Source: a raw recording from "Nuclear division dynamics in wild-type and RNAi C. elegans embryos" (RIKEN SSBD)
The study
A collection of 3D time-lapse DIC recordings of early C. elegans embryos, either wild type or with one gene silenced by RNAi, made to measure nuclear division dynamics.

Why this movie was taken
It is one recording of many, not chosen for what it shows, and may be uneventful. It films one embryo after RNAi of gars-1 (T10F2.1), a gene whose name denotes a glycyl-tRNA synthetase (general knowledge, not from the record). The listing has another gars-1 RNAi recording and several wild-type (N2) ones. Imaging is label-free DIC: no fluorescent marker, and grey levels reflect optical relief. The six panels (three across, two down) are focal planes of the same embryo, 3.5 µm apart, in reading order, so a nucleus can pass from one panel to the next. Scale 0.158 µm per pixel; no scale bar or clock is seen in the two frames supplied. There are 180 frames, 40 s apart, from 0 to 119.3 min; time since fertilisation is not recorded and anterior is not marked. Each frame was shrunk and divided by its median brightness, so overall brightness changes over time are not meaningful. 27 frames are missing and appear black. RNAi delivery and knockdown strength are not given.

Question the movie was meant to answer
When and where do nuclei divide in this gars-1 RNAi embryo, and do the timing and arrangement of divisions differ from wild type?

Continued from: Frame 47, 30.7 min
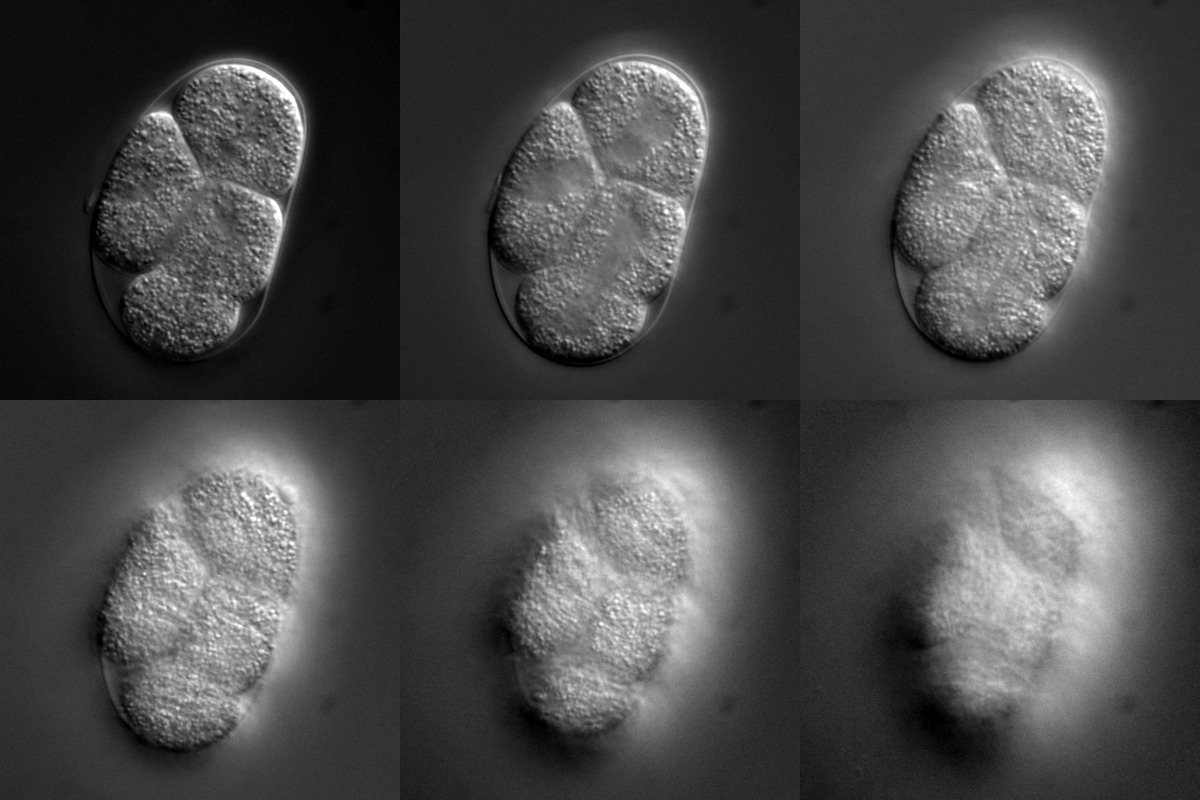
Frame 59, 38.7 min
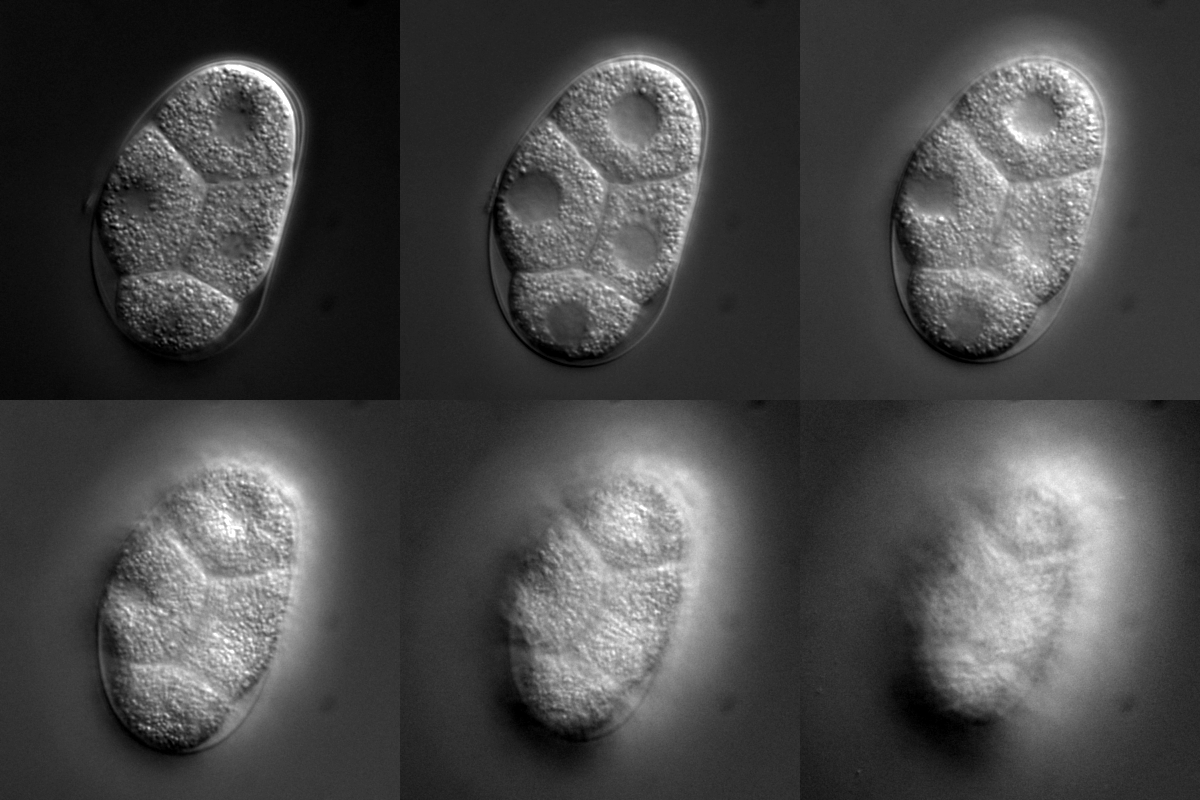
The embryo has completed the four-cell stage, and all four cells are rebuilding interphase nuclei. P1's furrow, incomplete at 30.7 min, has separated EMS from P2 by about 32 min. ABa's and ABp's nuclei become distinct first, by 33.3 min, with EMS and P2 following, so the AB lead persists. All the nuclei then expand, the AB pair remaining larger and spanning more focal planes, probably through nuclear import while DNA replicates. ABp's nucleus settles near its outer side, away from EMS.

The cells also relax from their rounded, mitotic shapes into broad contacts, closing the cleft between ABa and ABp and straightening the ABa–EMS and ABp–P2 interfaces. Adhesion and falling cortical tension probably drive this. The resulting diamond puts P2 against ABp and EMS but not ABa; in wild type, P2 signals through Notch to ABp and through Wnt to EMS, although signalling is invisible here.

The nuclei remain intact, with no entry into mitosis. The arrangement looks wild type; the next division times will better test whether GARS-1 loss slows the cycle.

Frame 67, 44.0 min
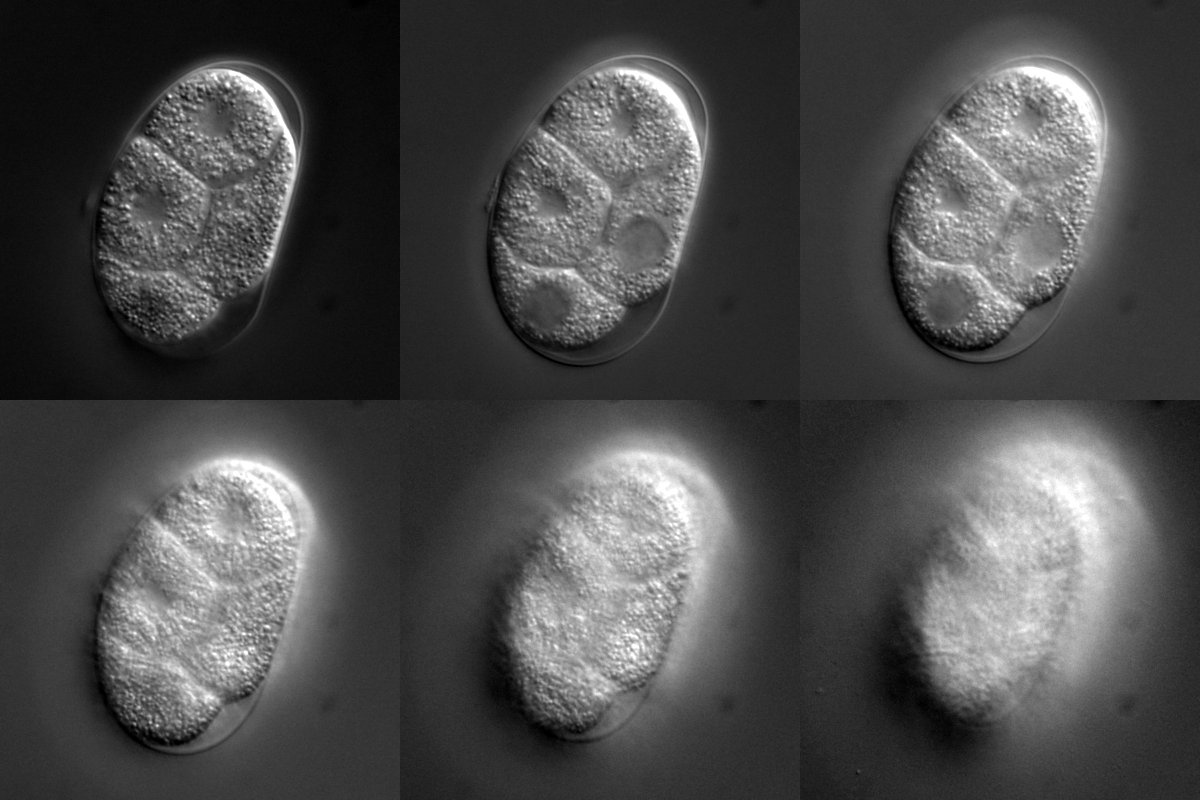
ABa and ABp are entering mitosis almost together, ahead of EMS and P2. Their nuclei stay large and sharply bounded through 42.0 min, then shrink into ragged yolk-poor patches by 43.3-44.0 min, so both envelopes are probably breaking down. ABp's nucleus has first moved inward from its outer side toward the cell centre, probably by dynein acting on its centrosomes. No elongated spindle or furrow is visible yet.

EMS remains in interphase or prophase, its nucleus enlarging with a clear outline, and P2's nucleus is also intact. EMS meanwhile bulges posteriorly beside P2, which shifts toward ABp's side, opening a cleft between them from about 40.7 min. Changing cortical tension and adhesion within the eggshell probably drive this.

Breakdown comes about 17 min after AB's, much like the gap between the zygote's and AB's. Four wild-type recordings from the same collection space these AB mitoses by only about 13-15 min, so this embryo is running somewhat slowly. A cooler recording could explain that as well as GARS-1 loss, because the temperature is not recorded.

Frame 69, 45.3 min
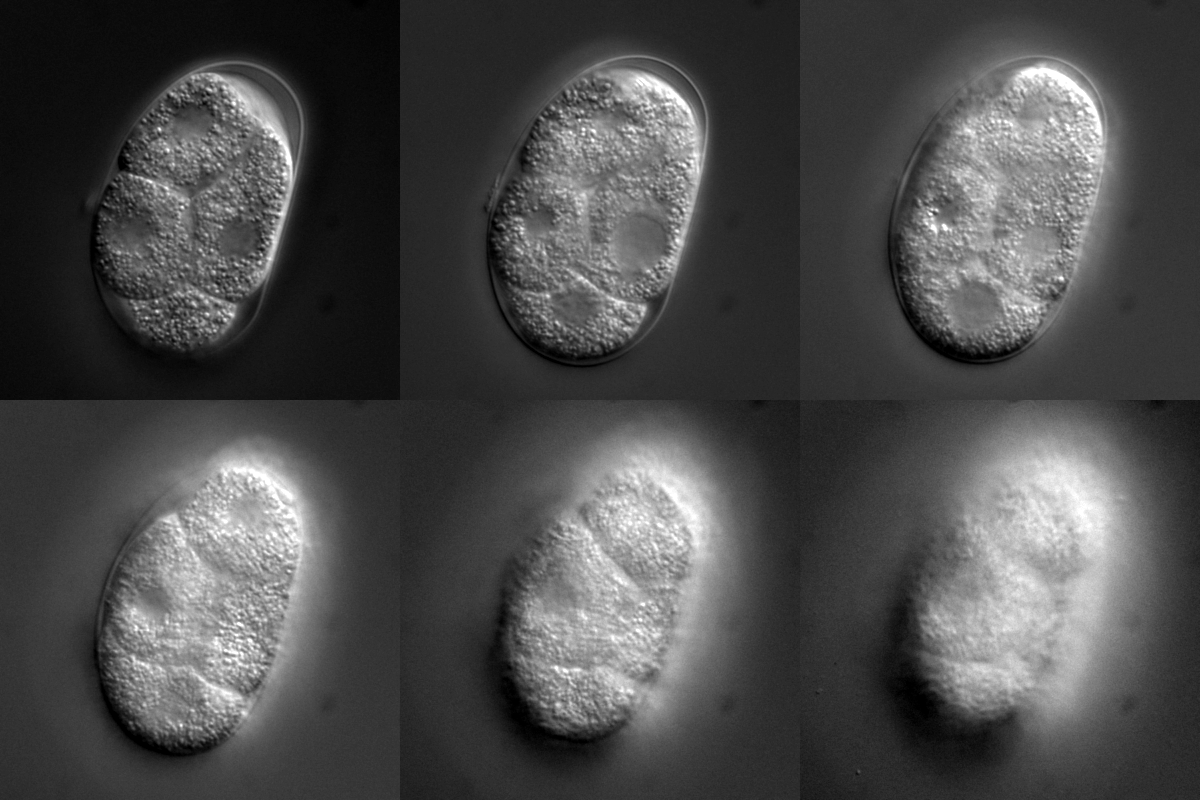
ABa and ABp are elongating and skewing together, as expected when their spindles enter anaphase. Each yolk-poor mitotic zone now tilts through depth. ABa's runs from the outer, ABp side in shallow planes toward the EMS side deeper down, while ABp's lies more posteriorly in shallow planes and more anteriorly in deep ones. Their shared boundary skews the same way, mostly after 44.7 min. In wild type, these spindles lie roughly left-right, and chiral actomyosin flows help tilt them so that left daughters end up anterior. If the deep planes are the embryo's left, this tilt has the normal handedness, but that is not recorded. Chromosomes are unresolved and no completed furrow is visible.

The EMS-P2 cleft largely closes and P2 spreads into the posterior gap, probably pushed by the elongating AB cells. EMS's nucleus shifts shallower and P2's inward, both still outlined, so neither cell is clearly dividing. The near-synchronous AB divisions show no gars-1 RNAi arrest.

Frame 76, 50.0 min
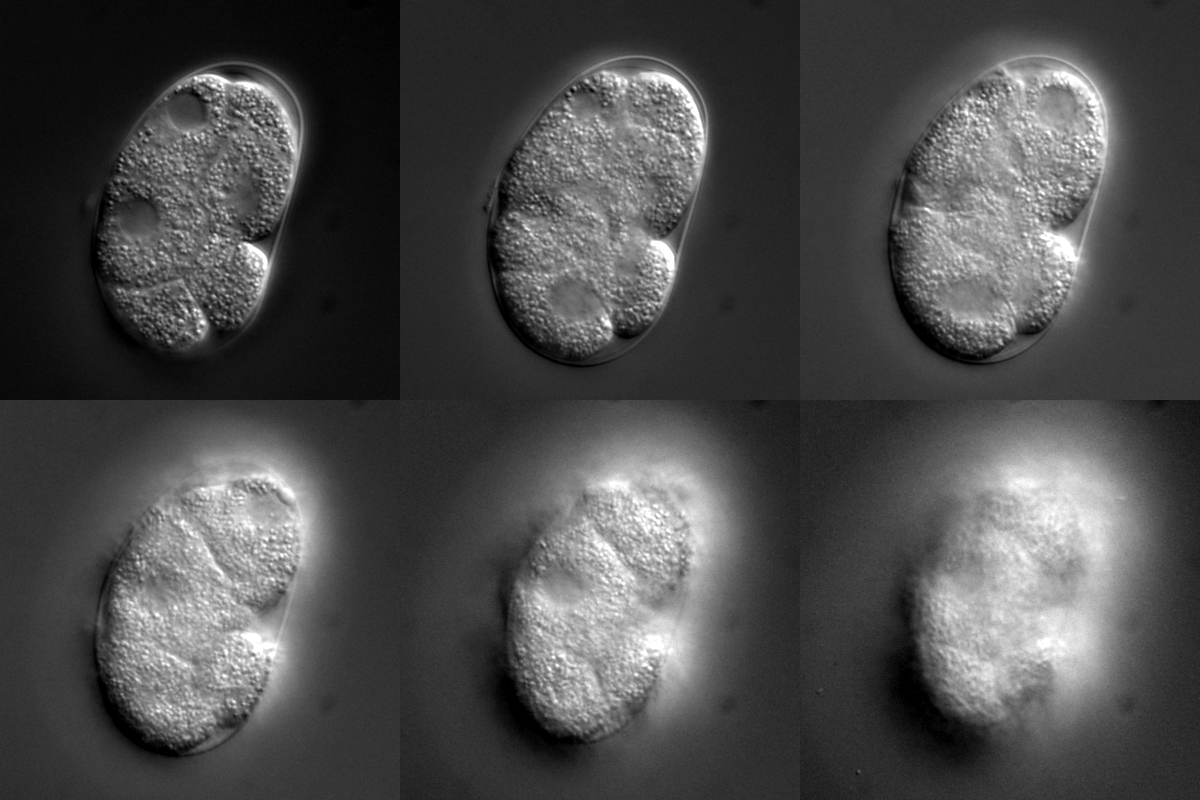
EMS has followed the AB cells through mitosis, leaving P2 as the only four-cell-stage blastomere still undivided. ABa is furrowing at its anterior end by 46.0–46.7 min. By 50.0 min, four AB-daughter nuclei sit in clear shallow and deep pairs, the deep ones more anterior, so the earlier skew has been carried into daughter positions.

EMS's nucleus is still a disc at 46.7 min, loses its sharp outline by 48.0 min (about 4 min after AB breakdown) and becomes a clear zone elongated along the anterior-posterior axis by 48.7 min, probably a spindle. By 50.0 min a deep cleft separates anterior MS from a rounded posterior E, although complete abscission cannot be seen. In wild type, Wnt and Src signals from P2 orient this spindle, so the alignment fits intact signalling without proving it.

E pushes in beside P2, which is displaced toward the ABp side with its nucleus still outlined. The AB, EMS, then P2 order shows no gars-1 RNAi arrest.

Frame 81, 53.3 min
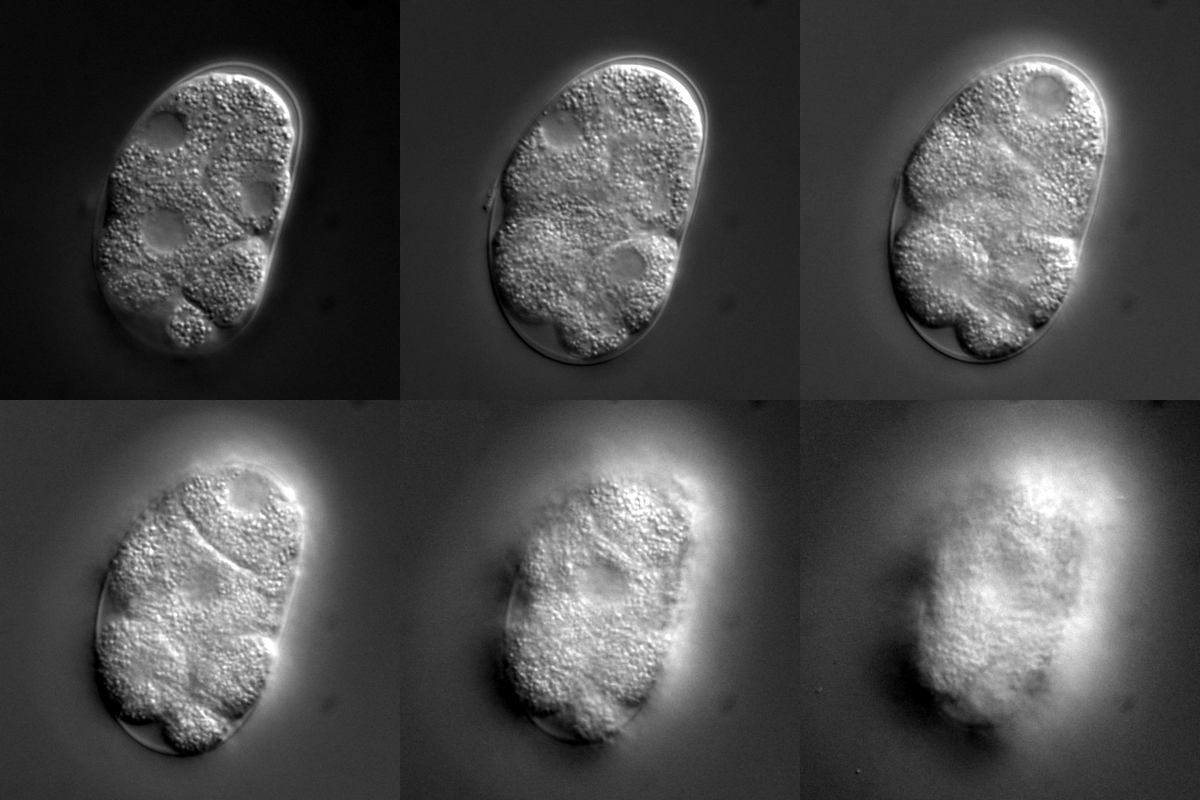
P2 has now gone through mitosis and is dividing unequally, which brings the embryo to its eight-cell arrangement. P2's nucleus is still a disc at 50.0 min, turns ragged around 50.7 min and is replaced by an oblique yolk-poor zone at 52.0 min, so its envelope probably broke down 3–4 min after EMS's. By 53.3 min a deep cleft, new since 52.0 min, sets off a small cell at the posterior pole beside E from a larger one on the ABp side. These fit germline precursor P3 and somatic C. Wild-type P2 normally places P3 beside E, probably partitioning germline factors with it. Abscission is not resolved.

E and MS rebuild nuclei, E's becoming a sharp disc by 53.3 min. The AB-daughter nuclei enlarge, and the two ABp-derived nuclei shift inward, while the notches between cells anteriorly and between MS and E narrow as mitotic rounding relaxes. The order and asymmetry still resemble wild type after gars-1 RNAi.

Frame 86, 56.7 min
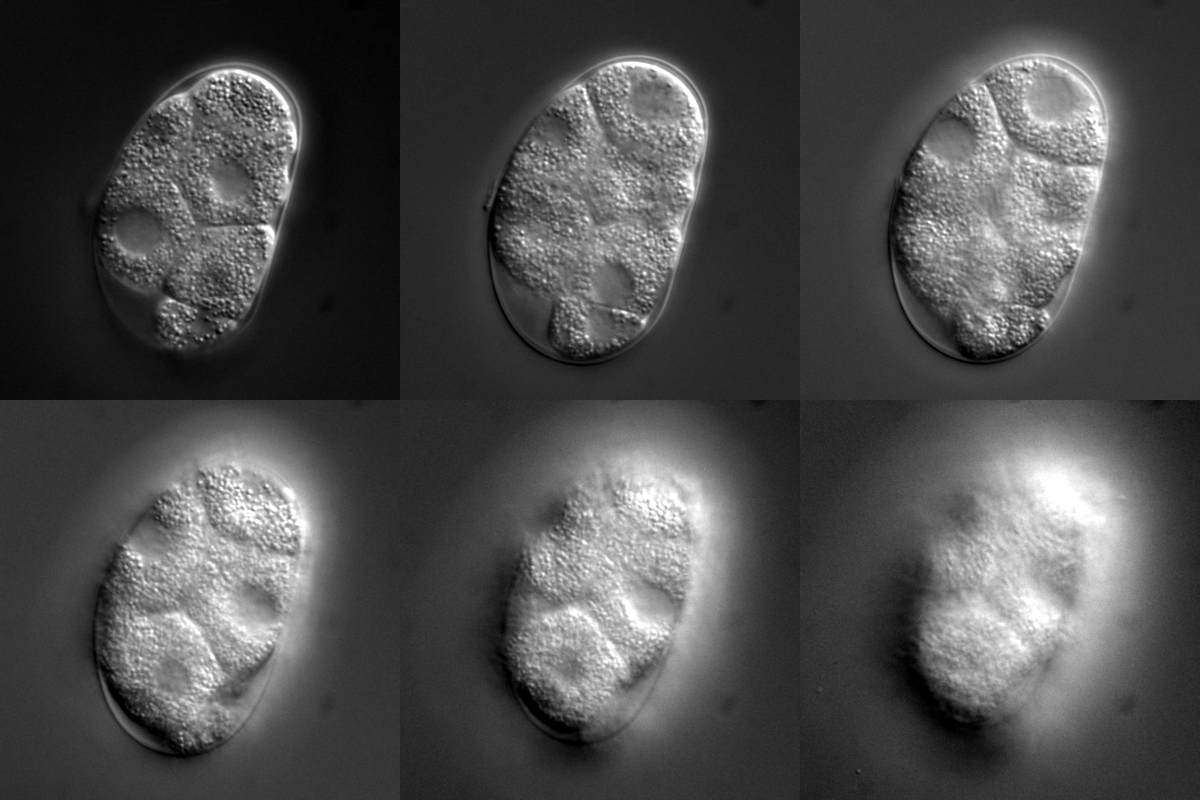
The eight-cell embryo rolls about its long axis inside a stationary eggshell while its cells remain in interphase. The turn is coherent: MS shifts from the ventral edge toward the centre of the shallow planes, ABpr moves dorsally, ABar and C sink deeper, ABpl crosses the deep planes toward the ventral edge, and ABal rises. Most of this happens between 54.0 and 56.0 min, then it slows. Reshaping after P2's division, settling within a confining eggshell, or chiral cortical flow could drive it. In wild type ABpl also migrates ventrally, so its move may combine rolling with its own crawling.

C now has a sharp, rounded border and probably a small, re-forming nucleus, and P3 stays against E at the posterior pole, so P2's daughters appear separate. Several nuclei enlarge, most obviously ABal's, ABpr's and MS's, probably as DNA replicates and import continues. No nuclear envelope breaks down, so the next AB division, not this roll, will test cycle timing after gars-1 RNAi.

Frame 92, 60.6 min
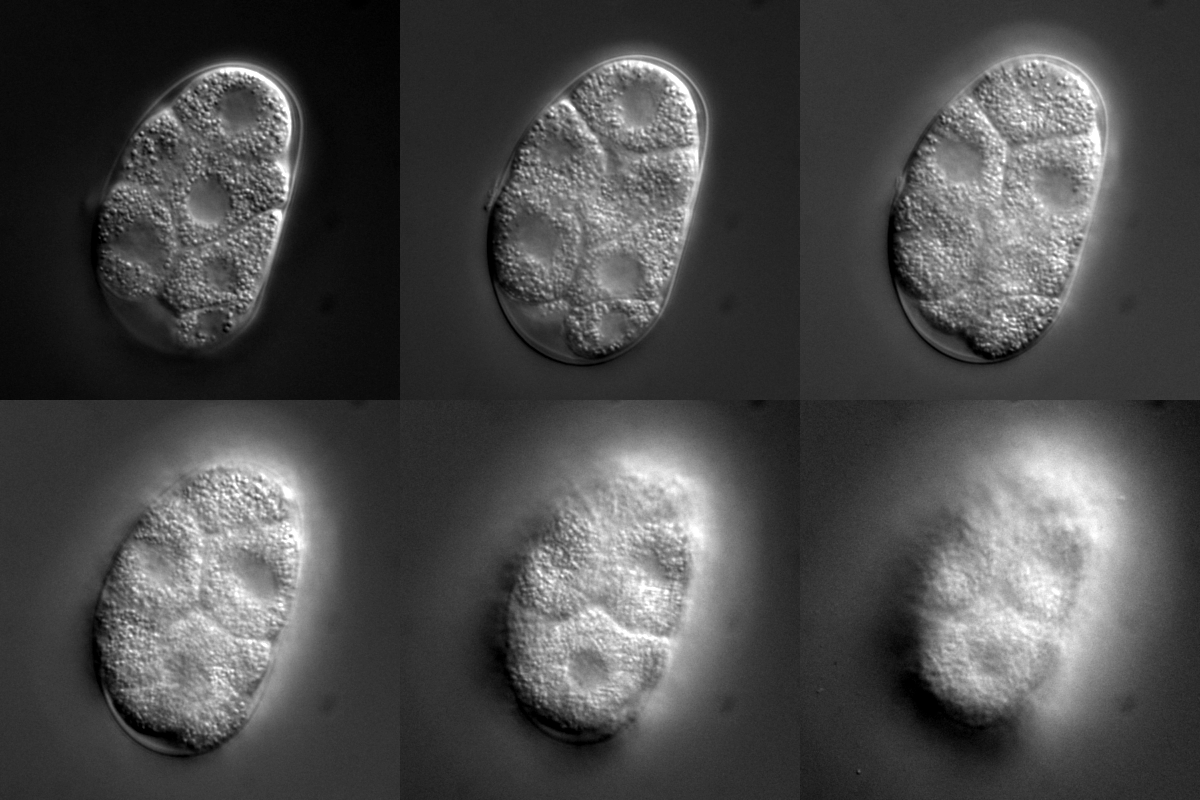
The embryo keeps rolling slowly about its long axis while all eight cells stay in interphase or prophase, so the slowing noted around 56 min was not the end of the turn. ABal's nucleus rises into the shallowest plane and ABpl's lifts from deep to middle planes, while ABpr's and ABar's sink. MS shifts further dorsally across the shallow face and C remains deep. This steady turn brings the ventral side toward the shallow planes; passive settling in the eggshell is plausible, perhaps with some independent movement of ABpl.

P2's daughters are catching up: C's nucleus becomes a clear, bounded disc and P3's becomes visible beside E, probably as import expands newly formed nuclei, although P3's could partly have moved into focus.

The AB-derived nuclei remain outlined about 17 min after ABa and ABp broke down. Four wild-type recordings from the same collection already separate these two AB mitoses by only about 14-15 min, so the cycle here is visibly longer; whether temperature or gars-1 RNAi is the cause cannot be told from this embryo.

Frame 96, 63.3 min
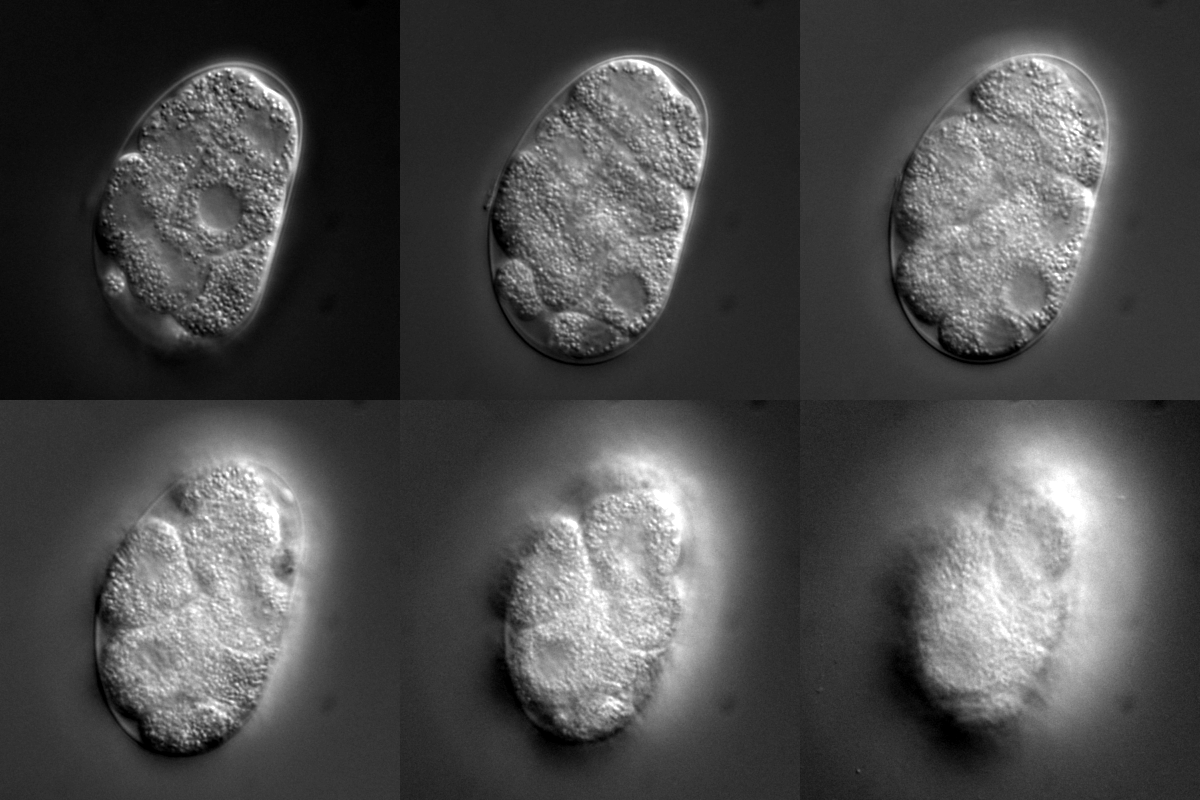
The four AB granddaughters have entered mitosis nearly together, ahead of MS, E, C and P3, starting the AB4-to-AB8 division. Their nuclei keep recognisable outlines at 61.3 min, ABpr's already stretching, then become ragged or elongated yolk-poor zones by 62.0-62.6 min, with ABal's the last to blur. ABpr's zone lengthens obliquely to the long axis in the shallow planes, fitting an elongating spindle. From 62.6 min a deep cleft separates the lengthening deep cells ABar and ABpl, and by 63.3 min an outer notch suggests that ABpl is starting cytokinesis, though no completed division is visible. Mitotic rounding probably opens these clefts and pushes a small granular lobe, probably from ABpr or the neighbouring C, into the posterior gap.

MS and E retain sharp nuclei and C's remains outlined. E and P3 sink a little while C rises, but the sideways drift of shallow against deep cells has stopped, so the roll is probably over and the rounding AB cells are more likely displacing their neighbours.

Breakdown comes roughly 18-19 min after ABa and ABp's, against about 17 before. Four wild-type recordings from the collection space these mitoses by 14-15 min, so this embryo's slowness persists.

